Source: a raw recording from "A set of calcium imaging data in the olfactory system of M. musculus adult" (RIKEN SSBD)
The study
In vivo two-photon GCaMP imaging of sensory neurons, their axon terminals in glomeruli, and mitral/tufted cells, comparing activity during nasal airflow (natural breathing, artificial sniffing or continuous flow) and during odors at several dilutions.

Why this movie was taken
It is one trial of a series with 'Hex' (hexanoic acid or hexanal, 1:100) under periodic or continuous airflow. This one is labelled periodic, taken to mean one artificial sniff per 0.6 s; another periodic file has the same caption. The target is mitral/tufted cells, probably dendrites in glomeruli (inferred); GCaMP variant and mouse genotype are not given. Both panels show the same 509 x 24 µm strip, 0.66 µm per displayed pixel. Top, gray: fluorescence, lightly smoothed. Bottom: dF/F against the mean of 47-52 s, 4 µm blur: black no change, red +30%, yellow +80%, white +150% or more, blue -25%, cyan -50%. 207 frames, 0.106 s apart, each the mean of 3 scans, cover 47.0-68.8 s of a 76 s recording. Odor onset, about 54 s, is inferred from other signals in the series; offset and sniff times are not recorded. Motion, bleaching and detector offset are uncorrected, so whole-strip shifts need caution.

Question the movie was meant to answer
Does fluorescence along the strip change with periodic airflow and around the odor period, and if so where, when and in which direction?

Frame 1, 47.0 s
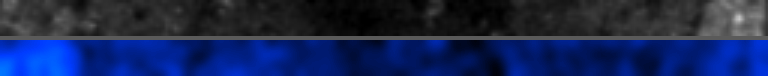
Mitral and tufted cells are the output neurons of the olfactory bulb. Each normally sends one apical dendrite into a single glomerulus, where its tuft receives glutamate from sensory axons that share one odorant receptor. Periglomerular and short-axon cells shape that input by inhibition, so an odor can raise or lower output. In other work, airflow alone drives sensory axons in about half of glomeruli, to differing degrees (PMC13116878), so each sniff can excite tufts even without odor. GCaMP reports calcium entering through synaptic receptors and spike-opened channels, and its slow decay blurs a 0.6 s rhythm but need not erase it. The trial asks how the odor, expected near 54 s, adds to or disrupts this airflow drive.

Before odor, the dendrites appear to be in a low-calcium phase: nearly the whole strip lies modestly below its 47-52 s mean. The drop is deepest, a little over a quarter, in a sharply bounded territory at the end opposite the brightest neuropil. That territory is probably one glomerulus caught between sniff-driven peaks, meaning its baseline already includes substantial activity. The fainter strip-wide deficit could be shared low activity, or motion or drift. The bright neuropil is about 17% low, but one moment cannot show how strongly either territory is modulated, and its high resting fluorescence depends on indicator expression as well as on activity.

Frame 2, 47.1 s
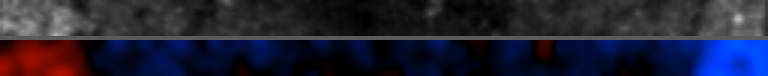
The dendrites in the end territory have just taken up calcium abruptly. In about a tenth of a second, GCaMP there climbs from a little over a quarter below its mean to about 15% above it, and the sharp border stays in place. A rise this steep and confined suggests many tufts in one glomerulus receiving synchronous sensory input, probably from a sniff, although one rise cannot establish the rhythm.

At the opposite end, calcium in the brightest neuropil falls to about 25% below its mean, so these tufts are modulated too. They are probably a second glomerulus at a different sniff phase. Their calcium may be decaying after earlier drive, or inhibition may be cutting their input; the frames cannot separate these. The tissue between has moved to within about 5% of baseline. Opposite changes without displacement of the landmarks argue against a uniform brightness shift or gross motion as the cause.

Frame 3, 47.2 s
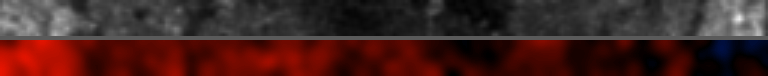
The brightest neuropil now takes up calcium as well, about one frame after the end territory. GCaMP there climbs from about 25% below its mean to its mean in a tenth of a second. Meanwhile the end territory rises only a little further, to about 25% above its mean, so its fast phase is probably ending. This order suggests that one sniff drives both putative glomeruli at different delays, perhaps because their sensory axons differ in airflow sensitivity or local inhibition holds back the later tufts. The low at 47.1 s therefore looks more like the trough before this glomerulus's own rise than sustained suppression.

The dendrites and neuropil between them also rise, to about 10–15% above their mean on the end territory's side but only 5–10% beside the bright neuropil. That could be weaker sniff drive, scattered light from active glomeruli, or a small focus or brightness shift. A shared shift alone would not explain the much larger recovery in the bright neuropil.

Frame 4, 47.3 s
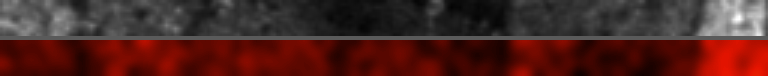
The two putative glomeruli are now in opposite phases: calcium in the bright neuropil's tufts is still rising while the end territory is already being cleared. In the bright neuropil, GCaMP goes from just below its mean to about 25–30% above it, with a sharp border against its neighbour. Its climb of over half its mean has taken about two frames, whereas the end territory made most of its rise in one. This suggests later and perhaps less synchronous sensory input, though slower local calcium handling could contribute.

In the end territory, GCaMP falls from about 25% to 10% above its mean, so its peak was near 47.2 s. The decline probably combines waning input, calcium extrusion and indicator unbinding; inhibition could speed it but is not needed to explain it.

The tissue between stays about 10% above its mean, following neither glomerulus closely. Scatter from them is therefore a less likely explanation, leaving weak sniff drive or a focus shift.

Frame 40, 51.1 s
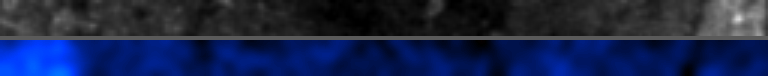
The mitral/tufted dendrites are still in a steady airflow-driven state, with no sign of a lasting shift before the expected odor. The pattern of 47.0 s has returned: calcium in the end territory is about 30% below its mean, while the bright neuropil and the tissue between are roughly 10% below. The approximately 4.1 s gap fits seven sniffs at 0.6 s, though a match of phase alone does not fix the period.

The order is preserved too. The end territory was already high at 50.8 s, the bright neuropil peaked near 50.9 s, and both then fell. The end territory lost about half its mean fluorescence in 0.3 s, so calcium clearance and indicator decay are fast enough to reset these tufts between sniffs. Stable delays probably reflect each glomerulus's sensory input and local inhibition.

The tissue between also swings, from slightly above to below its mean, so the 47.0 s deficit was probably a recurring phase rather than drift; weak drive, out-of-focus signal or rhythmic motion remain possible.

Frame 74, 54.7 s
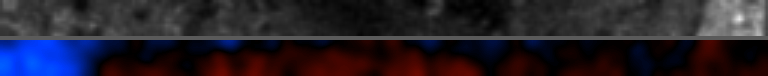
The mitral/tufted dendrites at both ends are still following the airflow rhythm in the same order, although odor is expected to have started about 0.7 s ago. Calcium in the end territory has fallen from about 20% above its mean at 54.4 s to about 25% below it now, the same depth and speed of clearance as near 51 s. The bright neuropil again peaks one frame or so later, at 54.5 s, and then falls back to its mean. The 3.6 s since the last frame fits six sniffs, so neither putative glomerulus shows clear odor excitation or lasting suppression yet. Odor may only now be reaching the receptors, or these glomeruli may be poorly tuned to it.

The tissue between has left its rhythm. At this point of every earlier cycle its calcium was still draining, to about 5–15% below its mean; now it turns up early, to 1–5% above, along its whole length. No landmark moves, and the end territory keeps its usual trough, so a shared shift is unlikely. The step is small and lasts one frame so far, but it is best read as the first recruitment of these dendrites, probably by odor.

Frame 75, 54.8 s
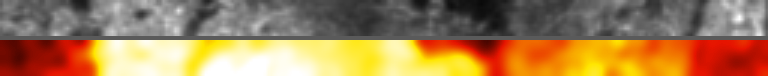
The odor has now probably reached the sensory epithelium on a sniff, strongly recruiting the dendrites between the two rhythmic territories. In one frame, GCaMP in the larger part of this tissue, nearer the end territory, jumps from close to its mean to well over 100% above it, exceeding 150% in places, while the part nearer the bright neuropil reaches roughly 45–80%. These steps, with dark gaps standing out in the neuropil, suggest several glomeruli with different odor sensitivity. Near-synchronous glutamate release and dendritic spiking would explain the speed.

The end territory rises from about 25% below to 20% above its mean. The size is that of an ordinary sniff peak, but the timing is not: at this point of the earlier cycles it was usually still climbing out of its trough, about 10% below its mean. Odor may be bringing its drive forward, although scatter from its newly active neighbor could add to it.

The bright neuropil reaches about 25% when its usual lag would leave it near −25%, the largest departure from its rhythm so far. Odor probably excites these tufts early in the cycle too, though scattered light or a shared shift could contribute. Uneven rises and sharp borders make motion alone unlikely. The middle tissue, weakly modulated before, is strongly responsive, apparently to odor.

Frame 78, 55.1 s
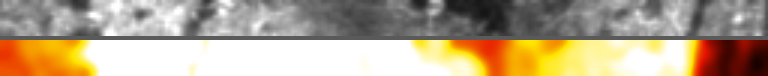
The odor response has spread and is held within this sniff, while the bright neuropil's tufts miss their usual peak. The middle dendrites nearer the end territory pass 150% above their mean by 54.9 s and stay there. Those bordering the bright neuropil climb from 45–80% to 100–150%, mostly in one frame, then level off; the stretch beside the dark gap stops near 80%. Continuing glutamate input and spiking, with slow indicator decay, probably sustain this plateau.

Calcium in the end territory peaks near 60% at 55.0 s, more than twice its earlier sniff peak. Its outer edge, away from the active neighbor, also reaches about 50%, so added odor drive is likely, although scatter steepens the gradient near the border.

The bright neuropil stays near 25% until 54.9 s, then falls to about 10% just when it usually peaks. Lateral inhibition from strongly driven neighbors, through periglomerular or short-axon cells, could cut its response. Reduced or earlier sensory input could do the same, and elsewhere suppressed mitral/tufted calcium was nearly always matched by reduced glutamate input (PMC8059884). Its sharp border with a highly active neighbor argues against scatter or a shared shift.

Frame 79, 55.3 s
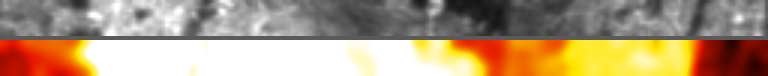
The odor-driven dendrites are now partly clearing calcium between sniffs, but at different rates. Those bordering the bright neuropil fall from 100–150% to roughly 80–120% above their mean. The middle tissue nearer the end territory stays mostly above 150%, where the dF/F display saturates, but its raw fluorescence has dropped only a few percent. Sensory input is probably waning between sniffs, with stronger or longer drive, or slow indicator decay, holding the latter part up.

The end territory drops to about 20–50%, lowest at its outer edge and higher toward its active neighbor. By the earlier rhythm it should already be about 15% below its mean and still falling, so its reset is incomplete. Residual odor drive could explain this, and the gradient suggests that scattered light or spatial blur also contributes.

The bright neuropil stays near 10% with little change. That is close to where its usual cycle would have it at this moment, falling from a peak; what it has lost is the peak itself. Whether its rhythm is merely flattened or displaced cannot be told until its next trough falls due.

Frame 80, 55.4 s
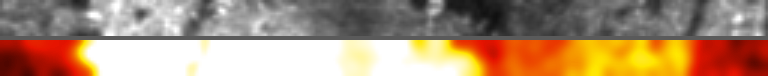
The bright neuropil's tufts have left their place in the sniff cycle: their calcium rises from about 10% to 20% above their mean when the earlier rhythm would have put them near −15% and still falling. The end territory, by contrast, keeps its timing. It is clearing, from about 35% to 20%, and a trough is due now, one sniff after the one at 54.7 s. That trough is simply some 45–50% of its mean higher than before odor, probably from continuing odor drive and slowly decaying calcium, with some scatter.

The bright neuropil also rose unusually early at 54.8 s, so odor may advance or delay its input relative to airflow drive. Alternatively, inhibition may be easing as its neighbor quiets: the adjoining odor-driven dendrites fall from 80–120% to about 60–80%. Opposite changes across this border argue against scatter or a shared shift, though the rise is modest.

The middle tissue nearer the end territory stays mostly above 150%, with one small patch slipping just below, so its odor-evoked calcium outlasts its neighbors'.

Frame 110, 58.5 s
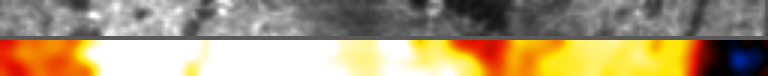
The odor response has persisted through several sniffs and pulses with them, and the bright neuropil has settled into the opposite phase from its neighbors. The tissue next to the bright neuropil falls from about 70–110% to 25–50% above its mean by 58.3 s, then returns to 70–110%. The stronger middle tissue dips to about 90–130% and mostly passes 150% again. Each sniff probably renews glutamate release before calcium has fully cleared, which argues against a single slowly decaying signal.

The end territory drops to about 10%, then climbs to 40–50%. That rise comes 3.6 s, or six 0.6 s sniffs, after the 54.8 s rise, so its timing is held while its peak has shrunk from about 70%.

The bright neuropil stays within about 10% of its mean, with a patch near −20%. It peaks when its neighbors are lowest and falls as they rise, as it has done since the first odor sniffs. Its cycle has moved by about 0.3 s, half a sniff, and its swing has shrunk to about a third, while its average stays near the pre-odor level. Sniff-locked lateral inhibition could produce this; so could odor-driven and airflow-driven sensory input arriving at different phases and partly cancelling.

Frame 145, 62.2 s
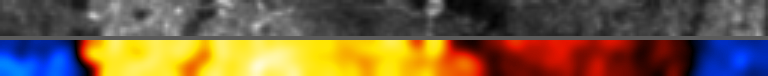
The odor plateau has collapsed, and what remains are sniff pulses on a falling floor. Between about 60.6 and 61.3 s, GCaMP in the middle tissue nearer the end territory drops from over 140% to about 45% above its mean, and the dendrites bordering the bright neuropil drop from about 70–100% to below their mean. A step this abrupt after six seconds, taken by all odor-driven dendrites together, fits odor removal better than receptor adaptation. The pulses persist: the stronger tissue falls to about 35–50% at 62.0 s and regains 75–105% within two frames, while the weaker resets to about −12% and reaches 15–25%. They could be airflow drive, made larger than before odor, or lingering odor.

The flanking tufts sink below their pre-odor average. The end territory slides from about 15–20% at 61.4 s to −25% with little sniff modulation left. The bright neuropil falls to about −45%, deeper than its earlier trough, then recovers to −20%, and it now rises in step with its neighbors. Its antiphase relation ended with the plateau, so it depended on odor; inhibition driven by strongly active neighbors would fit, as would loss of odor input to these tufts. Bleaching cannot restore a phase, though it could deepen the deficits.

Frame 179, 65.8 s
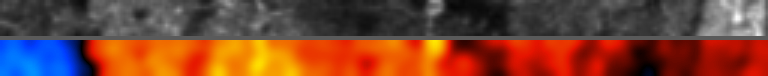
The odor-driven dendrites now reset between sniffs, and the bright neuropil's tufts have regained their sniff response. At the same point six sniffs later, GCaMP in the middle tissue nearer the end territory reaches about 40–60% above its mean instead of 75–105%, after a trough near baseline. The pulses shrank over the first few sniffs after the plateau and have held at about 45–75% since 64 s, still several times their pre-odor size. Airflow drive with lasting enhancement, or lingering odor swept in by each sniff, could sustain them.

The bright neuropil rises from about −26% to +22% within two frames, close to its pre-odor swing, a recovery built up sniff by sniff since about 62.6 s. It rises with its neighbor and a frame before most of the middle tissue, the reverse of their pre-odor order, because the middle tissue now peaks later in the sniff.

The end territory remains depressed: its calcium sinks to almost −50% and reaches only −30%, though this is its first clear sniff rise for several seconds. Persistent inhibition or reduced sensory drive could explain this; bleaching alone would not spare the bright neuropil's peak. One compact profile, with a dark center and a thin process like a small cell body, stays about 40% above its mean while surrounding tissue resets. It falls between peaks about as fast as its surroundings, so its raised floor suggests sustained activity rather than slow clearance.

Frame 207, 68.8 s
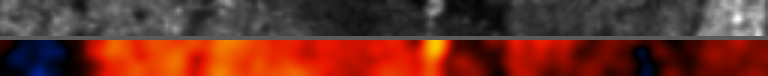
The end territory's tufts have largely regained their sniff response, and the end territory again leads the bright neuropil. In one frame to 68.7 s, calcium there jumps from about 27% below its mean to its mean, then levels off. The bright neuropil is lowest at 68.6 s, near −26%, and reaches about +16% by 68.8 s, again about a frame behind. At the matching phase five sniffs earlier, the end territory was still near −30%; its peaks have climbed with almost every sniff since, so inhibition or weakened sensory drive has been lifting gradually. Bleaching cannot explain this rebound. Recovery is partial, since its pre-odor peak was 20–25% above its mean.

The odor-driven middle tissue resets to about 5–10%, then pulses to 30–40% and is still rising in the last frame; its preceding peak reached about 60%. It now trails the bright neuropil, whereas before odor it rose first. Both the larger swing and the delay persist, so residual odor or a lasting change in these dendrites' response to airflow is likely.

The compact, cell-body-like profile falls from about 80% to 40% over three frames before rising again. Its clearance is therefore not slow, and sustained excitation between sniffs fits better.

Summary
Mitral/tufted dendrites collect sensory-axon input in glomeruli, and local inhibition shapes their output. Before odor, two putative glomeruli followed a rhythm of 0.6 s: the end territory swung from about −26% to +22%, and the bright neuropil, about 0.13 s later, from −27% to +28%. The tissue between swung weakly. It left this rhythm at 54.7 s and jumped at 54.8 s as odor probably arrived, with large areas above 150% by 54.9 s. The plateau lasted about 6 s and pulsed with each sniff. Meanwhile the bright neuropil kept its average but lost about two-thirds of its swing and moved half a cycle, peaking when its neighbors were lowest. At 60.7 s all odor-driven dendrites dropped within a few frames, which fits odor removal better than adaptation. Afterward the middle tissue pulsed more strongly and later in the sniff than before, while the flanking tufts sat low. The bright neuropil's swing had returned by about 65 s and the end territory's partly by 68.8 s.

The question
Yes: fluorescence changes with the sniff rhythm in every part of the strip, and with odor in most of it. The 0.6 s rhythm is present before and after odor, though nearly lost in the end territory for a few seconds after it. Sniff times were not recorded, but a second periodic trial repeats the pre-odor rhythm and two continuous-flow trials of the same tissue lack it, so it depends on pulsed airflow. In all four trials the large increase begins at 54.6–54.8 s, lasts about 6 s and pulses at 0.6 s even under continuous flow, where odor itself may have been pulsed. Direction depends on place: the middle rises strongly and the end territory modestly. The bright neuropil changes phase with little change in mean, yet rises about 50% under continuous flow, to a similar absolute level. Odor therefore excites these tufts too, largely replacing the airflow drive rather than simply suppressing them. Landmarks show no displacement that could produce these changes. One odor cannot establish specificity, and odor timing is inferred.

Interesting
1. After odor, middle dendrites pulse to about 60%, several times their pre-odor swing, until the movie ends. The second periodic trial repeats this, and neither continuous-flow trial shows it. The pulses therefore need pulsed airflow; lasting sensitization, or residual odor swept in by each sniff, could enlarge them. I am confident of the effect, not its cause. Measuring odor at the nose with a photoionization detector, with sensory-axon imaging, would separate them.

2. During odor the bright neuropil's rhythm shifts by about 0.3 s in both periodic trials and falls back in step within a sniff or two of odor ending. Sniff-locked lateral inhibition, or odor and airflow inputs of different phase, could do this; elsewhere, suppressed mitral/tufted calcium usually mirrored reduced glutamate input (PMC8059884). I am confident of the shift. Imaging glutamate with dendritic calcium, with local GABA-receptor block, would test it.

3. The end territory sinks to almost −50% after odor and recovers last. It falls to a similar absolute level in the continuous-flow trials, below their pre-odor baseline, so loss of airflow drive alone is not enough, and its recovery excludes simple bleaching. Inhibition or reduced spontaneous sensory input remain candidates.

4. A compact profile with a dark center and a process, probably a cell body, stays about 40% above baseline between sniffs after odor in this trial and remains raised in the second periodic trial, but not under continuous flow. That makes a chance focus shift unlikely; I am moderately confident of prolonged excitation. Targeted recording would identify the cell.

